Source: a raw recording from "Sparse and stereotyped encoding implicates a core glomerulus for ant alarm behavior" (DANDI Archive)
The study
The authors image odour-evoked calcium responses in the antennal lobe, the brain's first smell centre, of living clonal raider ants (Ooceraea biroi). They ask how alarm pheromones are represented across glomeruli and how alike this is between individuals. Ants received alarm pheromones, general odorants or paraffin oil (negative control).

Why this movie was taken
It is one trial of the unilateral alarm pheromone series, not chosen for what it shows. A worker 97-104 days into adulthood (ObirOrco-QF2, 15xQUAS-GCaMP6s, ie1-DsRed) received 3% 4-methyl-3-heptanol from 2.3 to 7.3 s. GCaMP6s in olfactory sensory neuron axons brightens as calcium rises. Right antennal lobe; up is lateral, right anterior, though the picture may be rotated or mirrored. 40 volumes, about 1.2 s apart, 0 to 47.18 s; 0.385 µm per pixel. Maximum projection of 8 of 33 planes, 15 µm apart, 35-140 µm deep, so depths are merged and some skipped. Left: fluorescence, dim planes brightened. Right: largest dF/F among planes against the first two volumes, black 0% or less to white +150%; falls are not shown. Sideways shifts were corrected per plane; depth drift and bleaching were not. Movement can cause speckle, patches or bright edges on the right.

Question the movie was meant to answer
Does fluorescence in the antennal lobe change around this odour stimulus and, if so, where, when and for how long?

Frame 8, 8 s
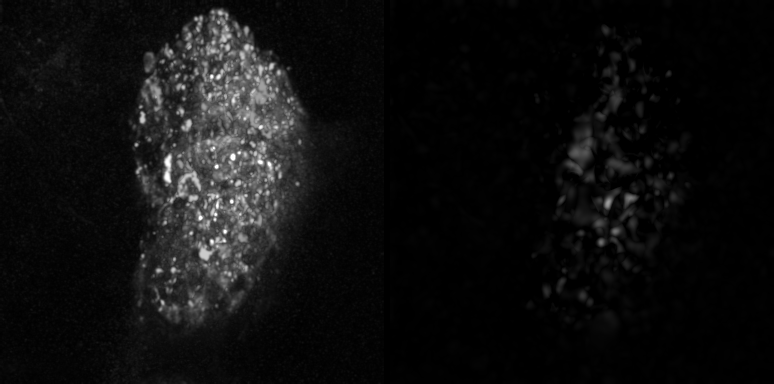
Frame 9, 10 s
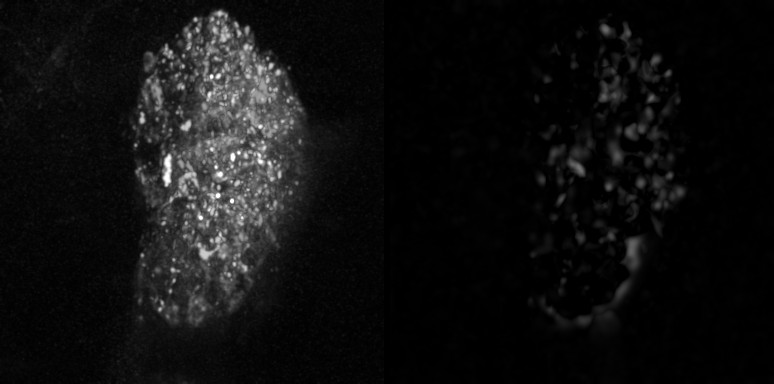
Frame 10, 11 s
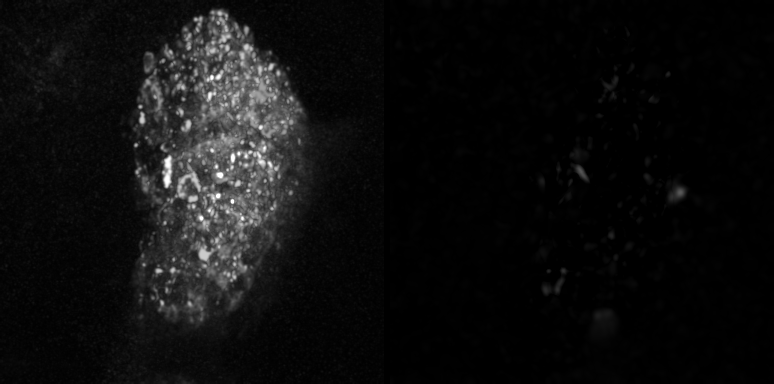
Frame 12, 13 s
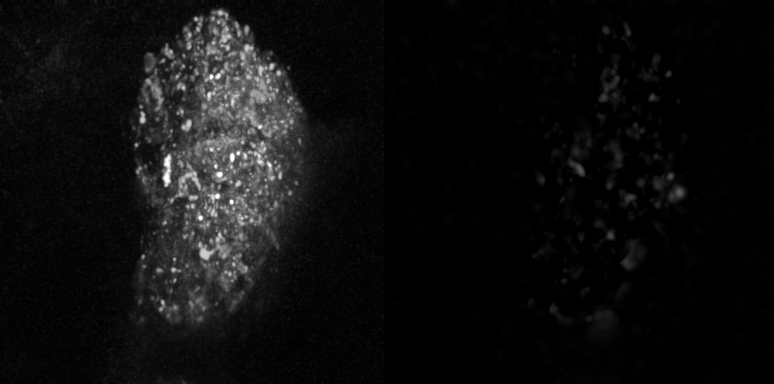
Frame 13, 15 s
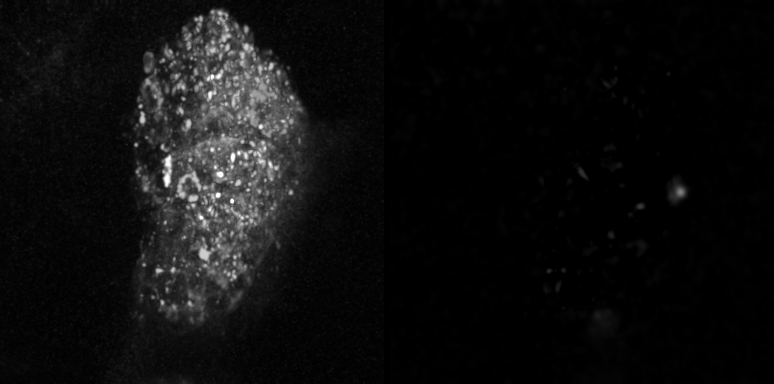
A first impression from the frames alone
Two responding sites share an onset but follow different time courses. Seen: the medial-tip patch is faintly visible at 8 s, near its plateau by 10-11 s, steady to about 18 s, about half at 23 s and gone by about 30 s. The anterior edge spot is still climbing when the medial tip is level and peaks as it fades. Inference: one odour pulse may be carried as an early, shorter input and a late, long-lasting one, which would let downstream neurons tell time since an alarm signal. Rivals: receptors with different affinity respond for different lengths to the same decaying odour tail, or the lobe tilts so that one site drifts into a sampled plane as the other drifts out.

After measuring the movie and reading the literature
Two smell-input sites follow one odour pulse differently
In one ant, a five-second puff of alarm scent lit two input sites of the smell centre at nearly the same time, and in both trials examined one faded sooner than the other, though lingering odour and different sensitivities may be all that is needed to explain it.

What cannot be tested comes first: no odour concentration was recorded, the depths are merged, and nothing shows what downstream neurons do. The time-since-alarm idea is therefore untested, and the best available test did not exclude the simpler account.

What is seen is real. After a puff of alarm alcohol, a tiny spot at the anterior edge of the antennal lobe and a faint diffuse patch at the medial tip brighten at nearly the same time, 8.5-9.7 s into the film. The tip levels near 10% and halves by 23 s; the edge climbs to about 65% at 23 s and is still at 35% at the end. The same ant given the same odour again shows the same two sites in the same order, so the pattern holds in 2 of 2 trials of one ant. The repeat is weaker: peaks differ by 3.6 s instead of 14.5 s, although half-decays still differ by about 16 s. A similar tip transient appears in another ant. The edge spot was found in no other ant.

The projection could have produced part of this. It merges eight planes, skips depths and hides falls. In the main film the lobe wobbles, and the edge dips as the tip brightens (correlation -0.53), as tilting would give. Removing texture components or keeping only steady frames leaves the order intact, and the repeat lacks that anticorrelation. But the repeat has widespread slow brightening, and there the edge is distinctive by its abrupt step, not by its late time course. Bleaching is a second worry: a whole-lobe correction erases most of the tip's fade, while brightness-matched neighbours leave it. I trust the local control more, but complete silence of the tip is not shown.

Biologically, the shared onset rules out an early and a late input. Different durations would follow from two sensitivities to one decaying odour. Such readouts should peak together, and they do not, which hints at adaptation or build-up. Yet a single monotone relation between the sites is not rejected in either trial (p about 0.05-0.06 in the main film, 0.09-0.26 in the repeat). A different spot in this ant climbs to 25 s for a different compound, so odour probably lingers (inference).

Glomerulus-dependent persistence is familiar: fly sensory axons show on, off and prolonged responses, and receptor type sets duration. The same group's ageing study plots time courses for six alarm-sensitive glomeruli. The source article could not be read. This is a modest new case of a known kind in one ant, best explained by two inputs with different sensitivity or kinetics reporting one slowly clearing odour.

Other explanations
1. Affinity only, 0.3 (within the 0.7 above). For: repeat rank correlation 0.70-0.72, monotone p=0.089 and 0.26; main p about 0.05-0.06. Against: later edge peak in 2 of 2 trials.
2. Tilt or depth drift makes much of the difference, about 0.15. For: fast anticorrelation -0.53 in main, texture drift, general slow brightening in the repeat, faint merged planes. Against: abrupt step at both sites after the odour, same pixels and order in both trials, no fast anticorrelation in the repeat, steady frames agree in main.
3. Bleaching makes a lasting tip signal look transient, about 0.1. For: whole-lobe correction. Against: brightness-matched local controls.
4. A time-since-alarm code read downstream: no test possible here; nothing speaks for it beyond the falling ratio. Under 0.05.

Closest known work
Nearest in system, PMC11265976 (opened): same species, reporter, imaging method and odour. Sparse alarm responses in PGb, PGa and G1-G4, time courses plotted, one altered decay noted (3-hexanone in PGb, slower in old ants). Differs: compares ages within a glomerulus, not two sites within a trial.
Nearest in kind, PMC5960692 (opened): fly sensory axon calcium responses are on, off or prolonged (medians 25, 44 and 27%), and the pattern collapses at odour offset; post-odour ORN patterns were neither odour-specific nor reproducible. Differs: measured odour pulses, residual odour cleared, baseline in most glomeruli within 20 s.
PMC3499765 (opened passages): response duration depends on receptor type in flies (electrophysiology, pulses up to 2 s).
PMC5524537 (abstract only): adaptation and kinetics in fly receptor neurons.
PMC13733831 (opened, 2,000 characters, no match): spontaneous activity in developing ants.
Left as new: only that these two sites in one ant differ in duration for 4-methyl-3-heptanol, in two trials.

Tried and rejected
Pure tilt as sole cause: not favoured after texture regression, steady-frame selection and the repeat, but not excluded for part of the difference. Whole-lobe bleach correction implied a persistent tip; it leaves a positive offset before the response because falls are clipped, so brightness-matched local controls were preferred; both are reported. Correction by the medial rim was unstable because the rim moved. Affinity-only was tested by monotone regression and not rejected at 5%. Edge spot in other ants sought with step maps and not found, although the same maps show the large spots in rec_15993420 and rec_15998403. Cannot be run here: single-plane depth registration, measured odour concentration, concentration series, paraffin control, the source paper's figures.

